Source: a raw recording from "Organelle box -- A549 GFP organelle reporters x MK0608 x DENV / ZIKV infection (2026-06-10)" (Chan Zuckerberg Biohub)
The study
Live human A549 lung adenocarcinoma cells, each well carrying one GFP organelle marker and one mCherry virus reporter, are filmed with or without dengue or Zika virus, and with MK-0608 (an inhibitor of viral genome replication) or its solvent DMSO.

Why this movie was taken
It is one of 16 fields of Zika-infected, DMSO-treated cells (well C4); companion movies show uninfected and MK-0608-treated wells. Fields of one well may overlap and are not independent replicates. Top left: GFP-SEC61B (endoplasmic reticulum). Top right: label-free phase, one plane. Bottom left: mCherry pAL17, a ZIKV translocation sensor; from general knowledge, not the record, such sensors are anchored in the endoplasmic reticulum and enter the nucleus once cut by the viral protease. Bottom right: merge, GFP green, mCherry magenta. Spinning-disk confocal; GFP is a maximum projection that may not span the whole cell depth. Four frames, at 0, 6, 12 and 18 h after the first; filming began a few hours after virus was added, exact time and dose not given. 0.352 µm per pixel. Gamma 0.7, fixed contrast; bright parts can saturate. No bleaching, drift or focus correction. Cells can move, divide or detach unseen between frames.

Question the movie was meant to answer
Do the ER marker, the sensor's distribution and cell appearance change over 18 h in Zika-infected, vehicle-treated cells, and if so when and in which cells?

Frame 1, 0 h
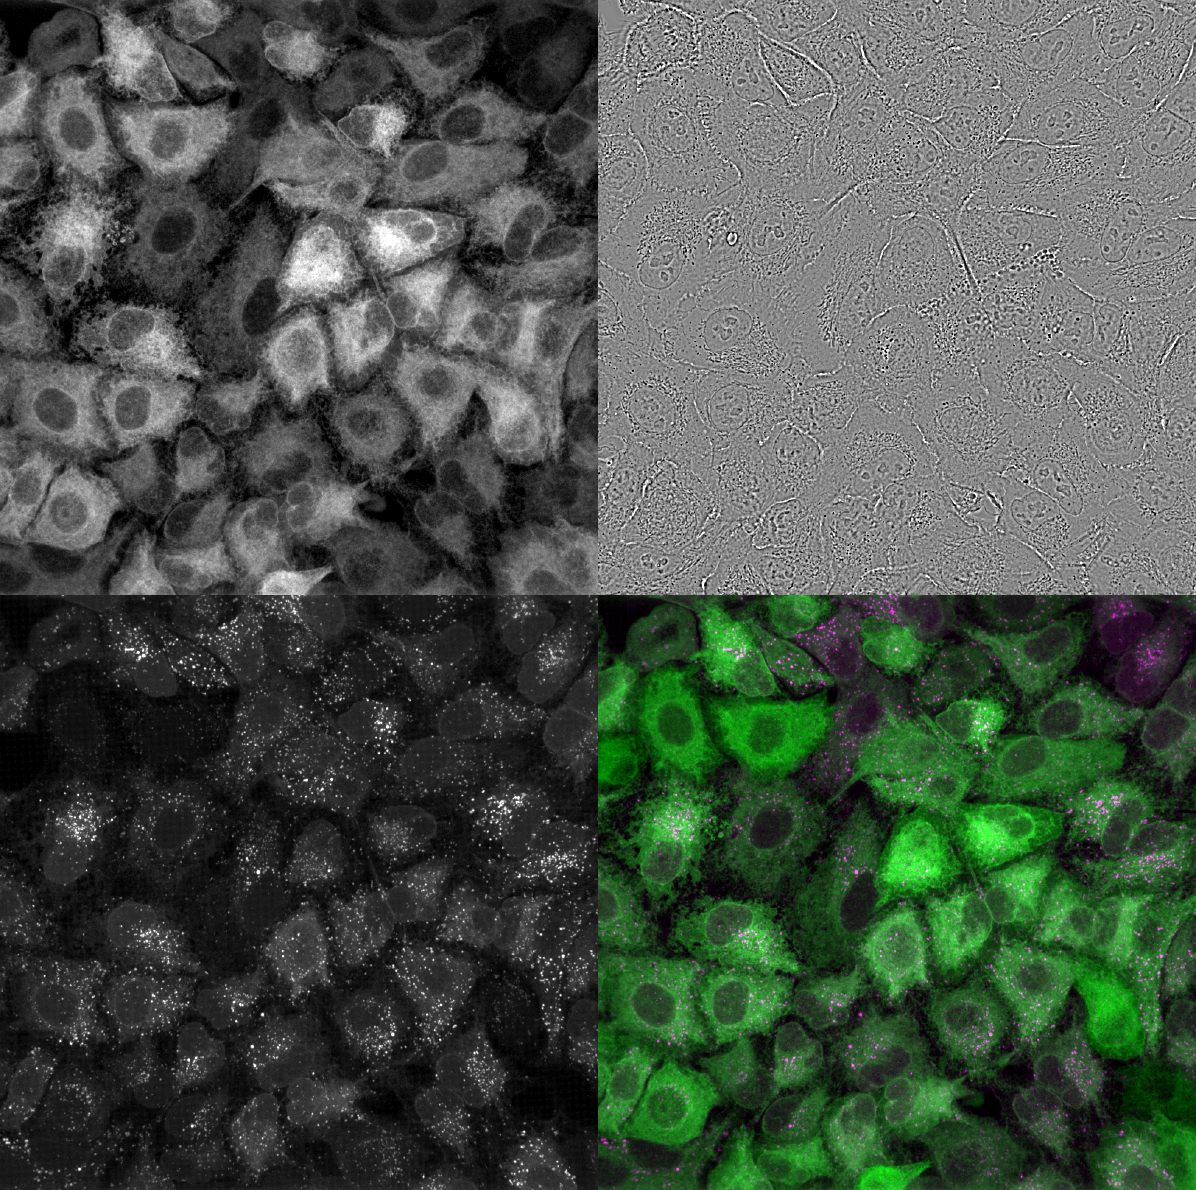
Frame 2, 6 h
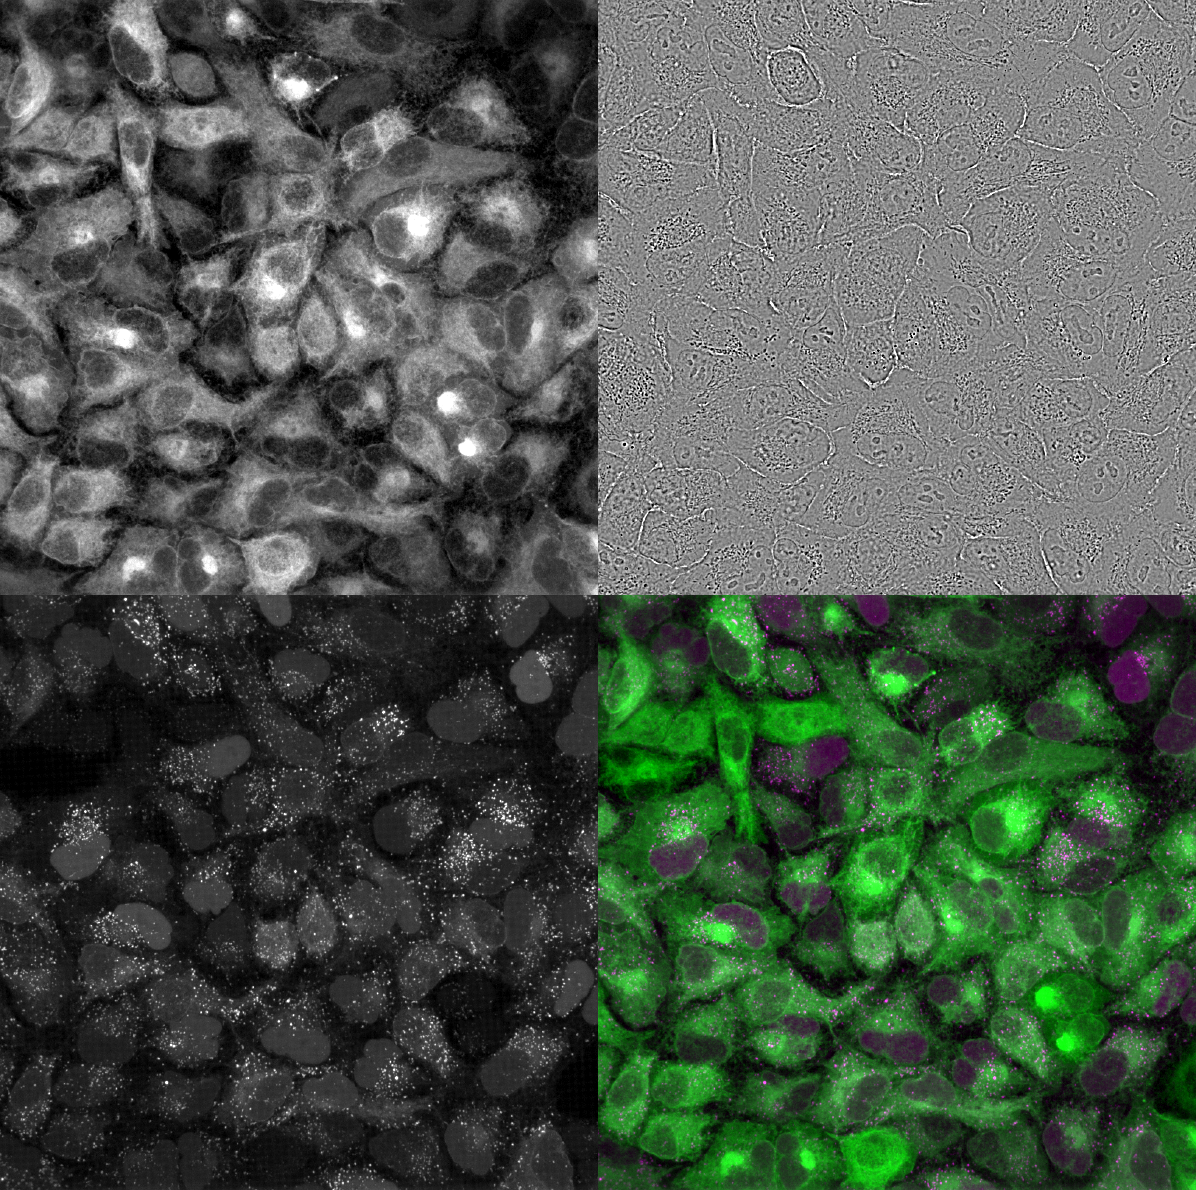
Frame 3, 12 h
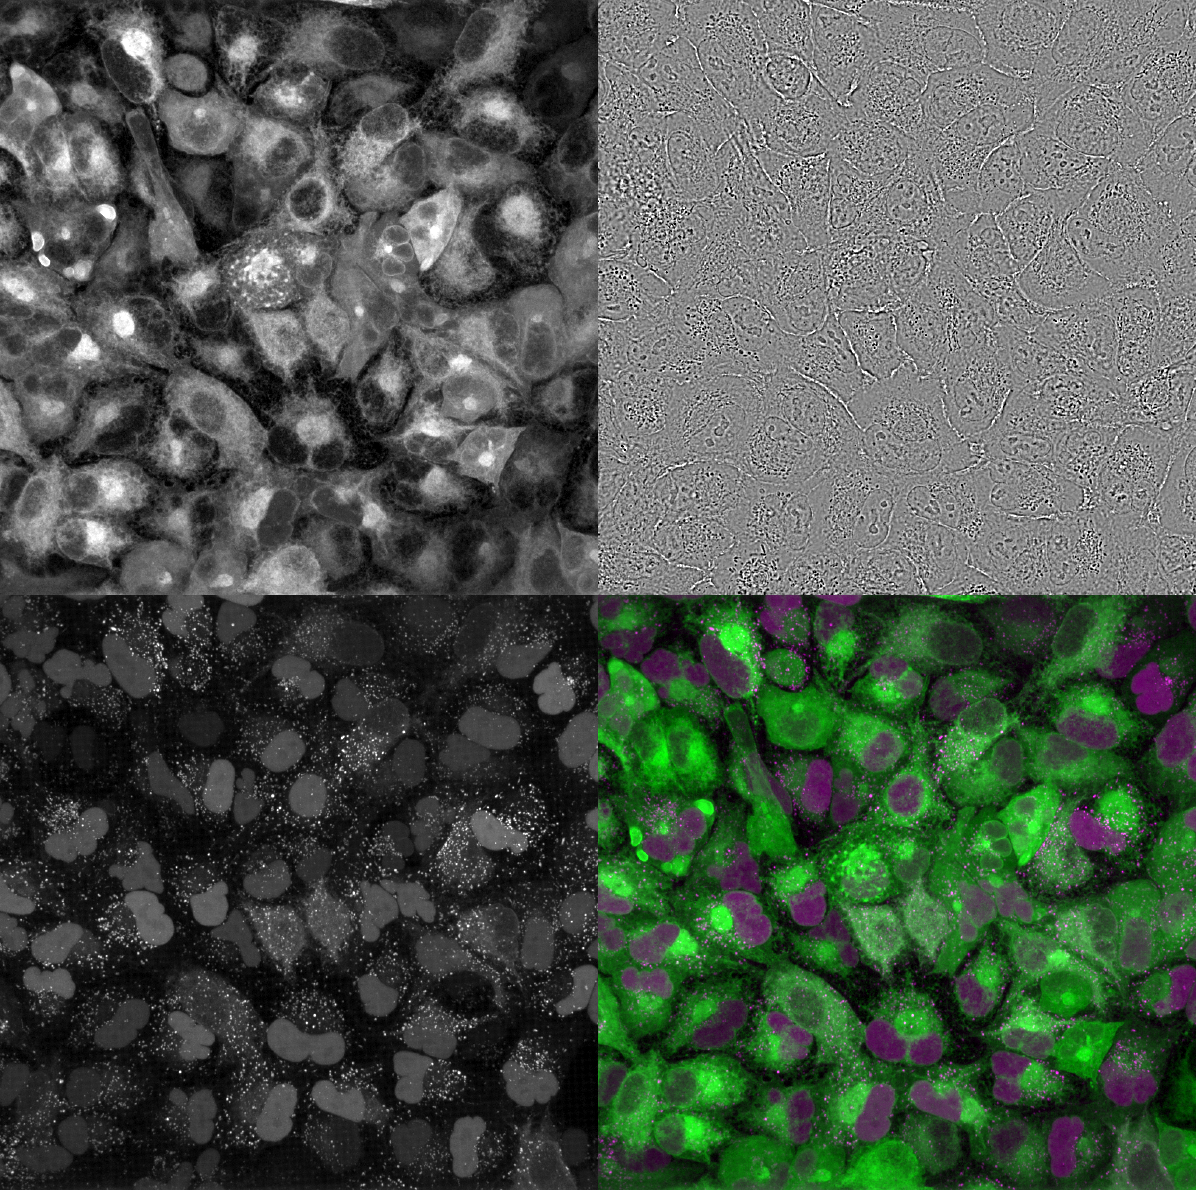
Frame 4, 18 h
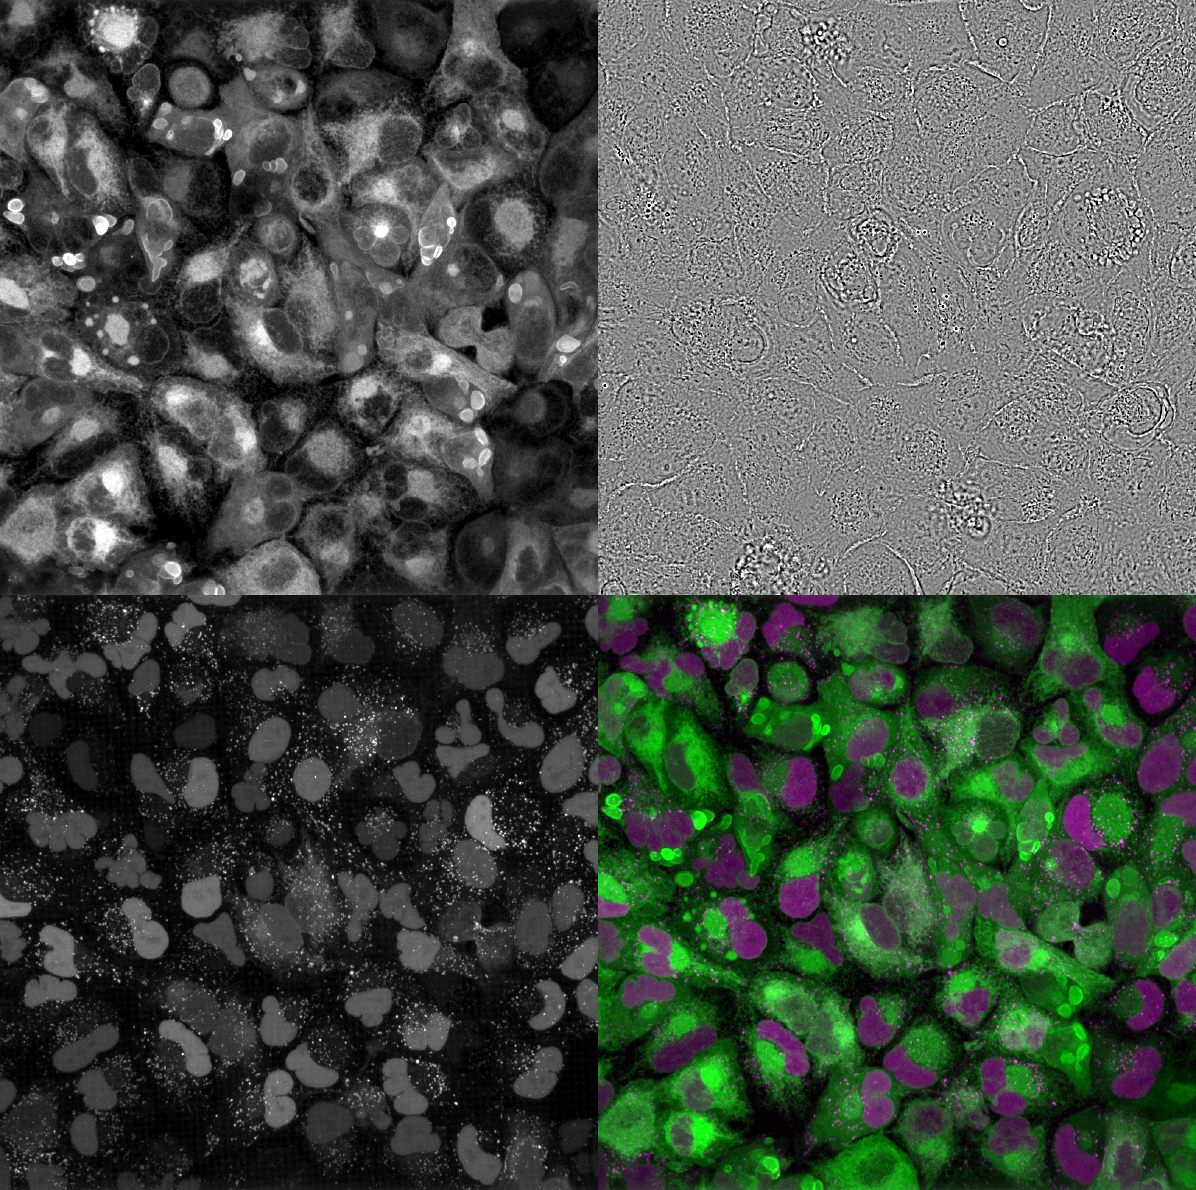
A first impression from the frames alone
SEC61B-bright oval rings and blobs form late at the cell edge. Frames: sharply outlined SEC61B-bright ovals, often in strings or clusters and mostly 2.5 to 6 µm long, are few at 12 h and numerous at 18 h. Many have a bright rim and a dimmer interior. They lie away from the juxtanuclear mass and appear in cells with and without a sensor-filled nucleus. From the earlier comparison, an uninfected field has almost none. Established: ER whorls in strongly stressed cells can form SEC61B rings of similar size. Inference: they could be whorls, swollen ER, ER-filled surface blebs or large vesicles being shed. The edge position is not an obvious prediction of juxtanuclear replication compartments, so they may be a separate late output of remodelled ER.

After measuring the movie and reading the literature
Zika-infected cells show bright ER ovals late
Between 12 and 18 hours of filming, sharply outlined bright ovals of endoplasmic-reticulum marker became common in three of three fields from one Zika-infected well and stayed rare in two uninfected fields and one drug-treated infected field; they resemble known stress-induced ER whorls, but their identity was not tested.

Zika virus remodels the endoplasmic reticulum and can gather it into a mass beside the nucleus. The finding concerns bright ER-marker ovals that come later.

The tests that would identify them could not be run: no electron microscopy, luminal or plasma-membrane marker, z-stack or PERK inhibition is available. Edge enrichment and smoother surrounding ER were tested and came out negative.

The late rise is real in these movies. Strict counts of sharp bright objects increase to 55, 72 and 40 at 18 h in 3 of 3 infected fields, against 1 and 4 in two uninfected fields and 7 in one infected field with MK-0608. All infected fields come from one well. The contrast holds below local SEC61B brightness 0.3 but not in the 0.3-0.45 bin, and one uninfected cell has similar blobs. Only 15 of 38, 11 of 46 and 5 of 26 larger objects are measurably rimmed; the rest are solid-looking, so 'rings' describes a subset.

Two cells, chosen for their masses at 6 h, give a sequence: mass area falls from 57 and 43 µm2 to 3 and 7 µm2, and ovals are present at 18 h in both. Movement of membrane from one to the other is not shown.

Maximum projection could contribute: it can place structures from different depths at a false cell edge, merge neighbours and brighten interiors. It cannot by itself explain the treatment difference, since all movies were projected alike, but depth coverage is unknown. Six-hour gaps leave cell identity by eye; saturation touches 11-23% of the larger objects.

Rimmed ovals contain less sensor than nuclei but more than random cytoplasm in two of three fields, and their phase variation is slightly above random though well below two visible bleb clusters. Two of two measured nuclei of ring-bearing cells kept sensor from 12 to 18 h. Debris and nuclear fragments are thus less likely, not excluded.

The nearest paper opened, PMC8026990, shows oval GFP-SEC61B whorls in drug-stressed cells, preceded by condensed SEC61B. I put whorls at 0.45, swollen ER at 0.27 and blebs at 0.15. What remains new is the late appearance of similar ovals in Zika-infected A549 cells; the flavivirus ER papers opened do not describe it in the passages read, nor does the record. A luminal marker would separate whorls, which excluded such markers, from swollen ER.

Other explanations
1. Swollen or vesiculated ER, as in paraptosis-like death: about 0.27. For: rim with dimmer interior, late timing, vacuole-ringed rounded cells in the same field; PERK-null cells swell ER into large spheres. Against: the ovals lack the bright phase vacuoles of those cells, by eye.
2. ER-filled surface blebs or dying-cell fragments: about 0.15. For: clusters at margins, phase variation at ovals slightly above random in 3 of 3 fields (rimmed 41.1 v 37.4, 28.3 v 24.8, 36.5 v 30.3), one dying-looking uninfected cell. Against: two unmistakable bleb clusters score 62-72; 2 measured host nuclei keep their sensor. A single phase plane can miss them.
3. GFP-driven organised smooth ER needing infection as a trigger: about 0.08. Against marker level alone: below brightness 0.3 uninfected cells have few, and SEC61B overexpression did not raise whorl formation. For: in the 0.3-0.45 bin fields do not differ.
4. Nuclear fragments or overlap: about 0.03. Median mCherry in rimmed ovals is 0.016-0.032 against 0.10-0.12 in nuclei, but exceeds random cytoplasm in 2 of 3 fields, and up to 27% overlie a sensor nucleus.
5. Saturation, focus or display artefact for the whole finding: about 0.02.

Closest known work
Nearest: PMC8026990 (opened by passages): oval GFP-SEC61B rings shown by EM to be ER whorls after thapsigargin, PERK- and COPII-dependent, preceded by condensed SEC61B. Same marker, similar shape and size. Differs: drug-stressed rat NRK cells, no flavivirus, identity proved. Left as new: similar-looking ovals late in Zika-infected A549 cells. 
PMC10754076 (opened by passages): live Zika in HeLa, ER clusters converge into a perinuclear compartment; no late shrinkage or oval rings in the passages read. PMC7708840 (opened by passages): SEC61B-GFP STED of Zika-infected U87 cells at 48 h, dense central tubular matrix; no ring or whorl in the passages read. PMC9640912 (opened by passages): dengue, live ER marker with cleavage sensor; ER signal rises, no oval rings in the passages read. 
Not opened, opening text only: PMC6971992, PMC7150863, PMC7697661, PMC5915449: Zika and ER, ER stress, vacuoles, or EM of membranes.

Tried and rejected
Edge enrichment: no difference from random in 3 of 3 fields (score unvalidated). Smooth ER around the objects: no difference in 3 of 3 fields (p=0.56, 0.76, 0.46), and in the tracked pair roughness rose from 0.102 at 6 h to 0.148 and 0.133 after 0.209 at 0 h (hand-placed boxes), so loss of network is an unsupported visual impression. Uniform ball as a model for the rimmed subset: disfavoured, but ideal shells also overshoot. Micronuclei: disfavoured, not excluded. Well brightness alone: disfavoured below 0.3, undecided above. Looser thresholds set aside because controls then give about 10-20 hits per field.

